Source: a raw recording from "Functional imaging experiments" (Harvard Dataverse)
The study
Two-photon imaging of one mushroom body output neuron type (MBON03, MBON04 or MBON22) in 27 tethered flies, each recorded in five 5-min trials: alone, before, during, 1 h after and 2 h after a second fly enters. Housing (here single, inferred from the label "iso") also varies.

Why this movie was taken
It is trial 4 of 5 for this fly, 1 h after a second fly entered the arena, still together; the fly's first, alone trial is its control. A head-fixed adult female Drosophila stands on an air-supported ball. MBON04 (MBON-beta'2mp-bilateral) neurites express GCaMP6s and tdTomato. Three panels show one field: top, GCaMP6s (green, calcium); middle, GCaMP6s dF/F (black 0 or less, to pale yellow 1.5 or more; F0 is each pixel's 20th percentile); bottom, tdTomato (magenta, calcium-insensitive). Single plane, 0.311 µm/pixel, orientation unknown; 300 frames, 1.00 s apart, 0 to 300.6 s, each the mean of 8 raw frames. There is no timed stimulus; walking and encounters are not shown. Images are rigidly aligned and smoothed, with edges filled by reflection. Focal drift, deformation and bleaching are uncorrected, so changes shared with tdTomato may not be calcium. The authors excluded the first minute because laser onset appeared to affect fluorescence.

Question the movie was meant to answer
Does calcium in MBON04 neurites change over the trial while another fly is present, and if so when, where, and independently of tdTomato?

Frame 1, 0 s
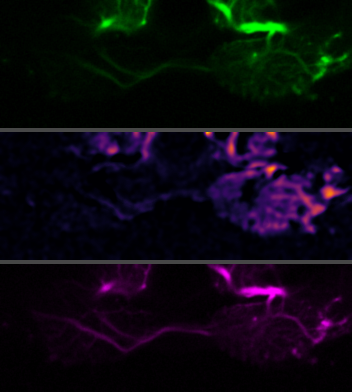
MBON04 is an output neuron of the mushroom body, the fly's associative learning centre. From other work, each hemisphere has one, glutamatergic, with only sparse dendrites in the β'2 compartment and dense axons to both hemispheres [PMC4273437]. Its dendrites pool Kenyon-cell signals at synapses that dopamine neurons adjust, other output neurons synapse onto its axon [PMC7909955], and activating a driver that includes this type promotes avoidance [PMC4273436]. This trial asks whether its calcium changes after an hour with another fly, although without the earlier alone trial no frame here can show a social effect.

The labelled neurites form a broad, fine-branched arbor on one side, thick processes and varicosities around it, and thin fibres running toward the other side that are probably commissural axons. Which branches are dendritic cannot be settled from this plane; because the dendrites are sparse, much of the arbor could be axon terminals.

MBON04's starting calcium is uncertain. dF/F is moderate through the fine arbor and higher in its lateral branches and swellings, but barely above baseline in the crossing fibres. In the curved process and lateral swellings tdTomato stands as far above its own trial floor as GCaMP6s does, so their heat is probably position or unbleached fluorophore. Only the fine branches show a modest GCaMP6s excess, about 48% against 32%. Laser onset could also contribute.

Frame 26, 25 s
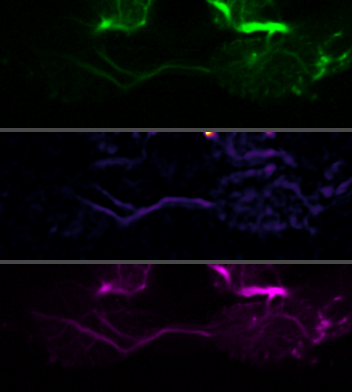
MBON04's calcium surges in the first seconds and then fluctuates rather than declining steadily, with movement exaggerating the swings in the curved process. By 2 to 4 s GCaMP6s has risen in the curved process (by more than half), the fine arbor (about a quarter) and all the crossing fibres, while tdTomato barely changes; the signal then eases by 8 to 12 s. A brief calcium rise shared by connected neurites explains this best, although laser onset could have provoked it.

The arbor is high again from 15 to 21 s, this time without a matching rise along most of the crossing fibres, and has fallen sharply by 25 s. In the fine branches GCaMP6s drops by about 23% and tdTomato by about 6%, so most of that fall is calcium. The curved process is less clean: it loses about 43% of its GCaMP6s but also 18% of its tdTomato, and the lateral swellings change shape, so different segments have probably entered the focal plane.

The fibres near 25 s stay at their earlier level rather than falling with the arbor, so the two can be partly uncoupled. All this lies within the excluded first minute.

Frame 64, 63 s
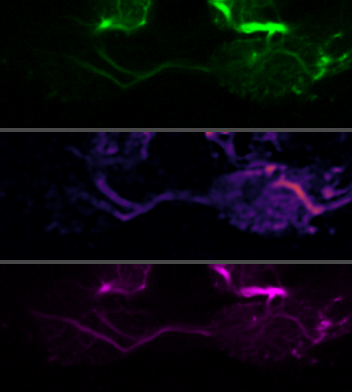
MBON04's arbor undergoes repeated calcium rises rather than settling to a steady level. dF/F climbs and dips several times, with crests near 32, 37 and 45 to 50 s, falls almost to baseline by 57 s, then is strong again by 62 to 63 s, just beyond the excluded minute. At 25 and 63 s tdTomato shows these neurites in nearly the same shape and no brighter, so the low at 25 s is a real calcium trough and the rise at 63 s a real gain. The hot patches at 44 s are less trustworthy, because the thick process and lateral swellings change shape in tdTomato too.

The rise at 62 s is shared across the arbor but strongest in the curved process, where GCaMP6s roughly doubles over baseline. Both crossing branches and the stretch they share rise with it, the shorter branch most, while tdTomato moves by only a few per cent. The probable axons and the arbor are therefore engaged together within the one-second sampling. Bursts of synaptic input, perhaps tied to walking or encounters, could drive this; neither is shown.

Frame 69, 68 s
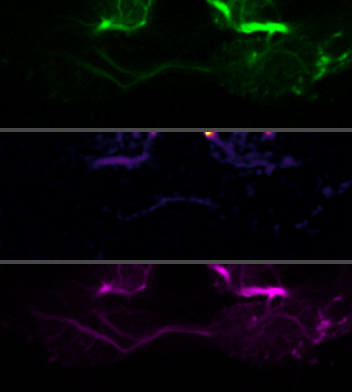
MBON04's arbor calcium falls back to near baseline within about five seconds, the clearest evidence so far that its rises are discrete transients. dF/F in the fine branches and curved process is still strong at 64 s, roughly halves by 65 s and is almost gone by 67 to 68 s. Over those four seconds the fine branches lose about a quarter of their GCaMP6s and only 3% of their tdTomato; the curved process loses 40% against 13%. Loss of focus therefore explains little of this fall. Excitatory drive probably ended, and the decline then reflects calcium clearance plus GCaMP6s's own slow decay, so firing may have stopped earlier than the signal suggests.

The crossing fibres follow a second or two later: the longer branch holds until 66 s and the shorter one reaches baseline at 68 s. A small rebound in the stretch nearest the arbor at 66 s has a matching one in tdTomato. The thick process on the opposite side brightens as the arbor falls, but by as much in tdTomato, so this is displacement rather than separate activity.

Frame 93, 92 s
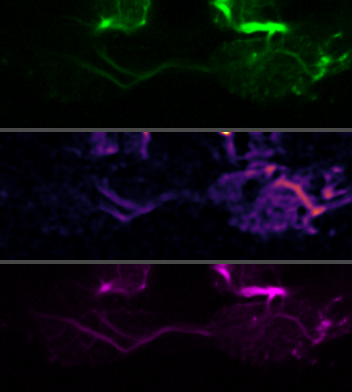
MBON04's arbor goes through two more bouts of calcium activity: a moderate rise that peaks at 73 s and persists unevenly to 81 s, then, after a low at 84 to 86 s, a stronger one that starts by 87 to 88 s and is highest at 92 s. The curved process leads in amplitude, with weaker dF/F throughout the fine branches. Between 68 and 92 s its GCaMP6s rises by nearly 90% while its tdTomato rises about 15%, so displacement adds to the signal but cannot account for it. The rise between 84 and 88 s also has similar tissue positions at its two ends, despite a brief jolt at 86 to 87 s, supporting renewed excitatory input of unknown source.

Both crossing branches rise with each bout, the shorter one most, at 72 to 73 s and again from 88 s, while their tdTomato changes by only a few per cent apart from the jolt. The probable axons therefore join these bouts. The horizontal process on the opposite side is a different case: it is high at 68, 72, 84 and 88 s and low at 76, 80 and 92 s, in step with tdTomato, so its alternation reports two tissue positions.

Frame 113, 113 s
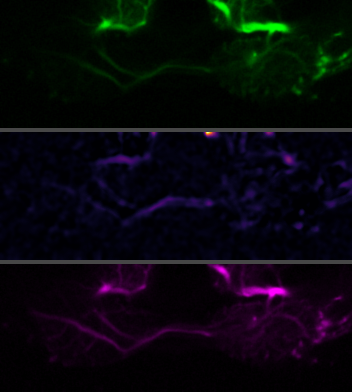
MBON04's arbor goes through its most prolonged calcium rise since the first minute, staying high for about eight seconds. dF/F declines through 96 s to a low at 99 s, jumps by 101 s, stays high to about 108 s with its crest near 104 s, then drops by 110 s to almost baseline at 113 s. In the fine branches GCaMP6s climbs by more than a third while tdTomato rises only about 6%, so calcium explains most of it. At 101 s the rise is already strong with the tissue undisplaced, although the thick process is displaced from 102 s onward. The curved process loses tdTomato too by 113 s, though far less than GCaMP6s, so focus exaggerates its swing. A sustained or repeated burst of excitatory input fits; movement and neural drive could both follow the fly's behaviour, which is not shown.

The crossing fibres, including the stretch nearest the arbor, rise sharply with the arbor at 101 s. The longer branch and shared stretch dip at 103 to 105 s, as tdTomato does, then partly recover, so that dip is displacement. At 110 to 113 s their remaining signal is partly matched by tdTomato. The opposite horizontal process's gain at 113 s is mainly refocusing, as it also brightens in tdTomato.

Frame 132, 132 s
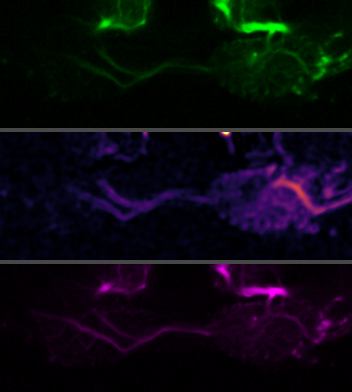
MBON04's arbor produces two more calcium transients, about 13 s apart, strengthening the case for repeated bursts of excitatory drive. The arbor is near baseline at 116 s, starts to rise at 117 s and peaks near 119 s, sharply in the curved process and more weakly in the fine branches. By 123 s only a weak remnant is left, mainly along the curved process, and by 126 s little remains. A faint rise at 129 s becomes a strong, arbor-wide one by 132 s, while tdTomato shows no comparable brightening. Movement explains these rises poorly: the first begins before the tissue shifts, and the thick process is similarly displaced at 126 and 132 s, yet the arbor is active only at 132 s.

Between the transients the crossing fibres fall below their usual floor. From 125 to 129 s the shorter branch sits about a quarter below its resting level, as do the faint fine branches beyond it, with tdTomato steady; the dF/F map shows this only as black. Resting calcium in these neurites is therefore not a fixed minimum. Inhibition or a pause in background firing could lower it.

The crossing fibres rise modestly with both transients, more completely at 132 s. This fits activity passing between the arbor and probable axons, or shared input; no direction is resolved.

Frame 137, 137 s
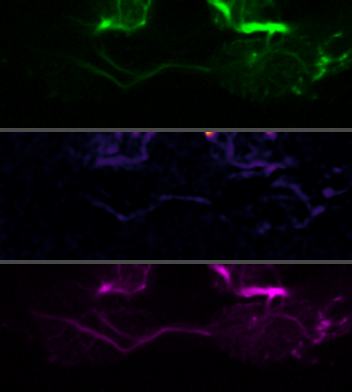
MBON04's arbor lets its calcium transient run down, completing the burst seen at 132 s. dF/F holds near its peak at 133 s, drops by 134 s and is almost gone from the fine branches by 137 s, leaving a faint trace in the curved process. tdTomato keeps both at similar brightness. The thick process shifts back and forth meanwhile, yet the arbor is bright at 133 s and dark at 137 s with that process similarly placed, so falling calcium explains the loss better than movement does.

Excitatory drive probably ended around 133 s, with the next few seconds reflecting calcium clearance and slow GCaMP6s decay. The fine branches reach baseline before the curved process, perhaps because they started lower, or because thin neurites clear calcium faster. The hot spot at the curved process's lateral end at 135 s coincides with a shift, so it is not secure evidence of local activity.

The crossing fibres fade too, less smoothly, and the stretch nearest the arbor again stays faintly positive.

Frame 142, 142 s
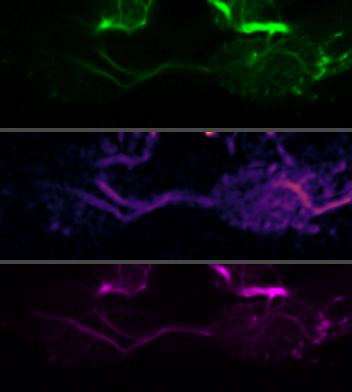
MBON04 starts another calcium transient about 10 s after the 132 s peak, and this one engages the arbor and the probable commissural axons together. The arbor sits near baseline from 138 to 140 s, then dF/F rises across the fine branches at 141 s and strengthens by 142 s, when the curved process and its lateral continuation are highest. tdTomato keeps these neurites in nearly the same shape as at 137 s and no brighter, so renewed calcium entry, probably from a fresh burst of excitatory input, explains this better than focus.

Both crossing branches rise at 141 s and are clearly elevated at 142 s, with faint patches among the fine branches beyond them. With no resolvable delay, spikes invading the axons or shared input both fit.

The curved process lags the fine branches at 141 s, but a small displacement may hide its onset. The opposite horizontal process peaks at 141 s and falls as the arbor climbs, consistent with movement rather than this transient.

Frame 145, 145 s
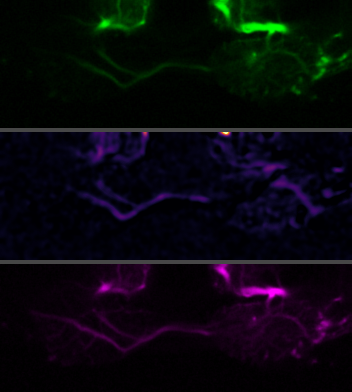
MBON04's calcium transient peaks and then collapses, lasting only about four seconds above half-height. dF/F is strongest at 143 s in the curved process. By 144 s the fine branches are dimming while that process stays high, and by 145 s the arbor is near baseline with a weak remnant along the curved process. tdTomato keeps the curved process at least as visible at 145 s as at 142 s, so loss of focus does not explain its fall. Excitatory drive probably ended by about 143 s, though the thick process shifts at 144 s and could sharpen the apparent decline.

The faint fine branches on the far side of the crossing fibres also rise and vanish with the arbor, supporting bilateral engagement through the probable axons or shared input. The crossing fibres recover unevenly: one branch fades strongly, while the other and the shared stretch remain modestly positive. Slower clearance or a residual position effect could explain this. The persistent band along the thick horizontal process is probably displacement.

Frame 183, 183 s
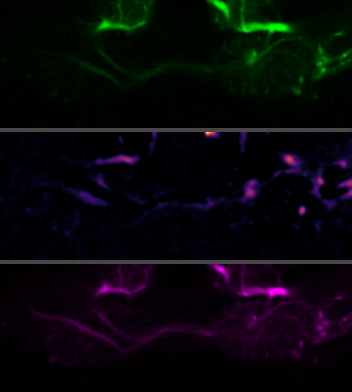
MBON04 shows a sustained rise of calcium that engages the crossing fibres as strongly as at any time after the first minute, then falls quiet. At 146 to 147 s the arbor is at baseline and the shorter crossing branch and far-side branches dip below theirs. By 149 s both crossing branches, the stretch they share and the fine branches on the far side have risen together, and they stay high for about nine seconds, reaching roughly 40% above floor near 153 to 155 s while tdTomato gains only about 10%. The arbor joins more slowly, weak at 149 s and highest at 153 to 156 s. The fibres may lead because axons are driven directly, but the tissue is shifted from 149 to 152 s and could hide arbor signal. Bilateral engagement through probable axons or shared input fits the far-side rise.

The activity ends by about 162 s. Smaller arbor rises follow at 164 to 165 s and near 169 s, then the fine branches stay at or below baseline from 173 to 187 s with tdTomato in them nearly unchanged, so low excitatory drive explains most of this quiet.

The curved process also fades in tdTomato after 173 s as an oblique process joining the medial swelling comes into view, so its loss is partly focus. The hot medial swelling, lateral swellings and end of the thick process track tdTomato and are weak evidence of local activity.

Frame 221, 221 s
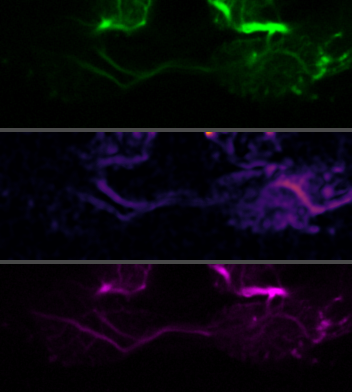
MBON04's arbor keeps cycling between quiet and raised calcium, with no sign that the transients themselves are weakening. Dim to moderate dF/F fills the fine branches and curved process from 189 to 195 s and is nearly gone at 198 to 202 s. A clearer transient runs from 203 to 209 s, the arbor is quiet again from 211 to 216 s, and a stronger rise begins at 218 to 219 s and is still growing at 221 s. The cleanest contrast is 202 against 221 s: tdTomato shows the curved process in a similar place and no brighter, so renewed excitatory drive explains the rise better than focus.

The hot pattern of 183 s recurs almost exactly at 215 s, again with the oblique process in view and the curved process faded in tdTomato. The medial swelling's changes follow tdTomato closely, so a local calcium rise there is unlikely. tdTomato in the fine branches stays within about 1% of its floor at both times, so their quietness is real even though the curved process cannot be judged.

The crossing fibres and the fine branches beyond them rise with the arbor at 189, 203 to 208 and 219 to 221 s. In the later two the shorter branch gains most, about twice the longer one, although tdTomato is brighter in the longer one, suggesting unequal axonal calcium or a difference in background.

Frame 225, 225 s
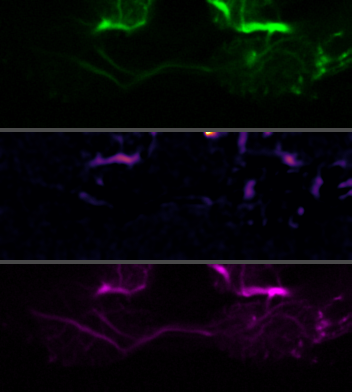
MBON04's calcium transient peaks at about 222 s and runs down within two seconds, probably because a burst of excitatory drive has ended. dF/F is highest in the curved process and fine branches at 222 s, drops in both by 223 s, with the curved process staying the brighter, and leaves only a faint trace by 224 s. tdTomato still shows the curved process through this fall, so falling calcium explains most of it, although the tissue begins to shift before the fall is complete.

The crossing fibres give cleaner support: both branches lose dF/F, the shorter one mostly after 223 s, while their tdTomato barely changes. Their later fall fits slower clearance in probable axons.

By 225 s the oblique process is prominent in tdTomato and the hot medial and lateral swellings return, as at 183 and 215 s, so these spots are probably displacement. The fine branches have lost about a third of their GCaMP6s since 222 s but only about 7% of their tdTomato, so the arbor's quietness here is mostly real.

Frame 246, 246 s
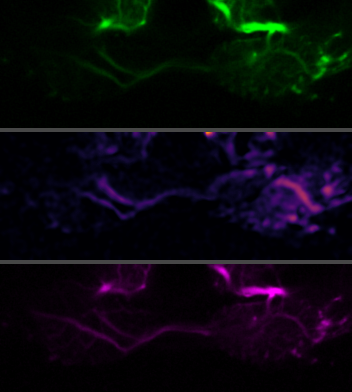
MBON04 first falls to one of its quietest spells, then produces a weak calcium bout at 234 to 237 s and a strong, arbor-wide one that starts at 244 s and peaks at 246 s. From 226 to 233 s GCaMP6s in the arbor, the shorter crossing branch and the far-side branches sits roughly 10 to 20% below its usual floor, while their tdTomato falls far less, so background calcium probably drops too. At 230 to 231 s the tissue swings back and the curved process brightens by over a third in tdTomato, yet the arbor stays dark: position alone does not produce the arbor's transients. The swellings' dF/F is high up to 229 s with the oblique process in view and vanishes with that swing, which supports displacement rather than local activity.

At 234 to 235 s the fine branches, both crossing branches and the far-side branches rise together while the displaced pattern persists, so fine-branch activity remains visible in that position.

After a low at 239 to 243 s, dF/F at 246 s is strongest in the curved process and continuous along the crossing fibres, with faint signal in fine branches beyond them. Its GCaMP6s has risen far more than its tdTomato since 239 s, favouring calcium over focus. The shorter crossing branch again gains most, as at 208 and 221 s, suggesting a consistent axonal difference or higher resting signal in the longer branch.

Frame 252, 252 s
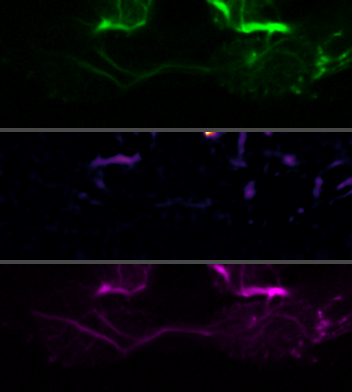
MBON04's strong calcium transient runs down over about five seconds, more gradually than the collapses near 144 and 223 s, so excitatory drive probably tapered rather than stopping abruptly. The curved process stays high at 246 and 247 s, eases at 248 s and is weak by 249 s. The fine branches retain moderate dF/F at 249 s, fade by 250 s and are near baseline by 252 s.

The oblique process and hot medial swelling return from 250 s, so displacement blurs the end of the fall. Still, tdTomato shows the curved process at 252 s, and most of its GCaMP6s loss came before the shift. The lateral continuation flares at 247 and 249 s but not 248 s, which fits alternating tissue position rather than separate bursts.

The crossing branches outlast the arbor, remaining elevated at 250 s and partly at 251 s, then nearly reach baseline while their tdTomato holds steady. This again favours slower calcium clearance in probable axons, although brief continued firing is possible.

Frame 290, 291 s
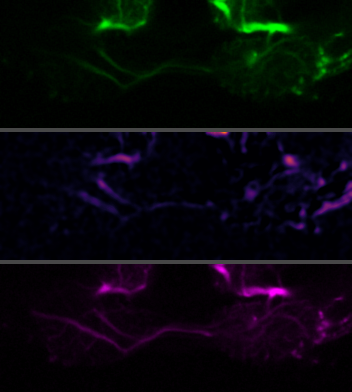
MBON04 keeps producing intermittent calcium rises: at 256 to 257 s, 267 to 270 s, a stronger one at 277 s and a small one at 288 s, separated by deep quiet. The contrast between 271 and 277 s is clear. The arbor and crossing fibres are at or below baseline from 271 to 275 s, then dF/F rises in the fine branches, the curved process, both crossing branches and the branches beyond them, while tdTomato brightens little, favouring renewed excitatory drive over focus. The rise at 267 s begins with the tissue still displaced and also reaches the far-side branches, so it is not a by-product of position.

The displaced pattern is present at 265 and 285 s, with hot spots in the thick processes and medial swelling that track tdTomato. The fine branches are dark then, and their tdTomato is only slightly lower, so drive is probably low. From 271 to 275 s the crossing fibres' shared stretch and shorter branch sink about 10 to 18% below their usual floor with steadier tdTomato, another drop in background calcium.

After the 277 s transient the longer branch stays raised to about 284 s, well after the arbor has faded. At 291 s both branches are again above their 252 s level with the fine branches only faintly raised, the tail of the 288 s rise. Probable axons seem to hold calcium, or keep firing, longer than the arbor.

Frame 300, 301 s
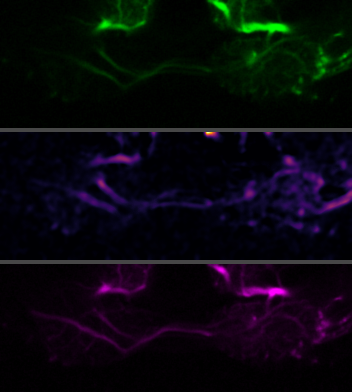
MBON04 ends the trial quiet and then enters another calcium rise. dF/F in the fine branches stays near baseline from 292 to 300 s, apart from a faint diffuse signal around 297 to 298 s. By 301 s it has risen through the fine branches, the curved process and both crossing branches, with signal in the far-side fine branches. The thick processes and medial swelling show the same displaced pattern at 299 and 301 s, and tdTomato barely changes, so a fresh burst of excitatory drive explains this better than focus. The recording stops before any peak or decay.

The shorter crossing branch dims within a second or two of 291 s, while the longer one stays raised to about 295 s with steady tdTomato. This favours the tail of an earlier transient, lasting longest in the longer branch, over a new one then.

Across the trial, MBON04 shows recurrent, largely arbor-wide transients that usually include the probable axons and are not reproduced by tdTomato. The arbor is above half its typical transient height for about a third of the time after the first minute. The link to the other fly remains untested here.

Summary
MBON04 pools Kenyon-cell input, which dopamine neurons adjust in other work, and sends dense axons to both hemispheres [PMC4273437]. Here its neurites produced recurrent calcium transients. Rises to about 50 s fall in the excluded minute. Later arbor transients peaked near 62, 73, 92, 104, 119, 132, 143, 154, 222, 246 and 277 s, with moderate or smaller ones near 165, 189, 205, 257, 267 and 288 s and another beginning at 301 s. Neighbouring peaks were mostly 10 to 24 s apart, and well-isolated transients ran down within roughly 2 to 5 s, probably as excitatory drive ended, calcium cleared and GCaMP6s decayed. The probable commissural axons and the fine branches beyond them usually rose within the same second as the arbor, and were highest near 143 and from 149 to 156 s. Both fluorophores faded slowly, so the floor sinks, but transient size relative to tdTomato shows no trend after the first minute. The tissue also moved between recurring positions, and hot spots in the thick processes and swellings follow tdTomato, so they mostly report displacement.

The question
Yes for calcium change; no answer on the social cause. Calcium in MBON04 changes repeatedly throughout the trial, in the fine arbor and curved process, and in the crossing fibres. It is largely independent of tdTomato: dividing GCaMP6s by tdTomato keeps every main transient. The best single cases are the fall from 64 to 68 s (fine branches lose about a quarter of GCaMP6s, 3% of tdTomato), the matched positions at 137 and 142 s and at 225 and 301 s, and the swing at 230 to 231 s, when tissue moves and the arbor stays dark. In the thick processes and swellings, calcium cannot be separated from movement. The same fly's alone trial also shows recurrent arbor transients, fewer by the same measure (11 peaks against 16 after the first minute) but with swings at least as large and often longer. Such transients therefore do not require another fly. Whether company changes their rate or size needs behaviour and more flies, since trial order and focal depth also differ.

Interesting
Between transients the shorter crossing branch and far-side branches sometimes sink below their usual floor, by up to about a quarter (125 to 129, 146 to 147, 226 to 233 and 271 to 275 s). MBON04 may have background firing that inhibition or loss of input interrupts. Confidence is moderate for the dips, low for the cause. Voltage imaging or electrophysiology would test it.

The crossing fibres often outlast the arbor by one to three seconds (119, 222, 246 and 277 s), but not at 143 s. Slower axonal clearance, continued firing or direct input onto the axons could explain this; other output neurons do synapse there [PMC7909955]. Confidence is low to moderate. Fast volumetric imaging with a voltage indicator would separate them.

The shorter crossing branch usually gains more dF/F than the longer one, although its tdTomato is dimmer; exceptions come near 101, 150 and 281 to 285 s. It could carry more calcium per spike or belong to the other hemisphere's cell, or differ only in baseline or background. Confidence is moderate for the pattern, low for the cause. Single-cell labelling would test it.

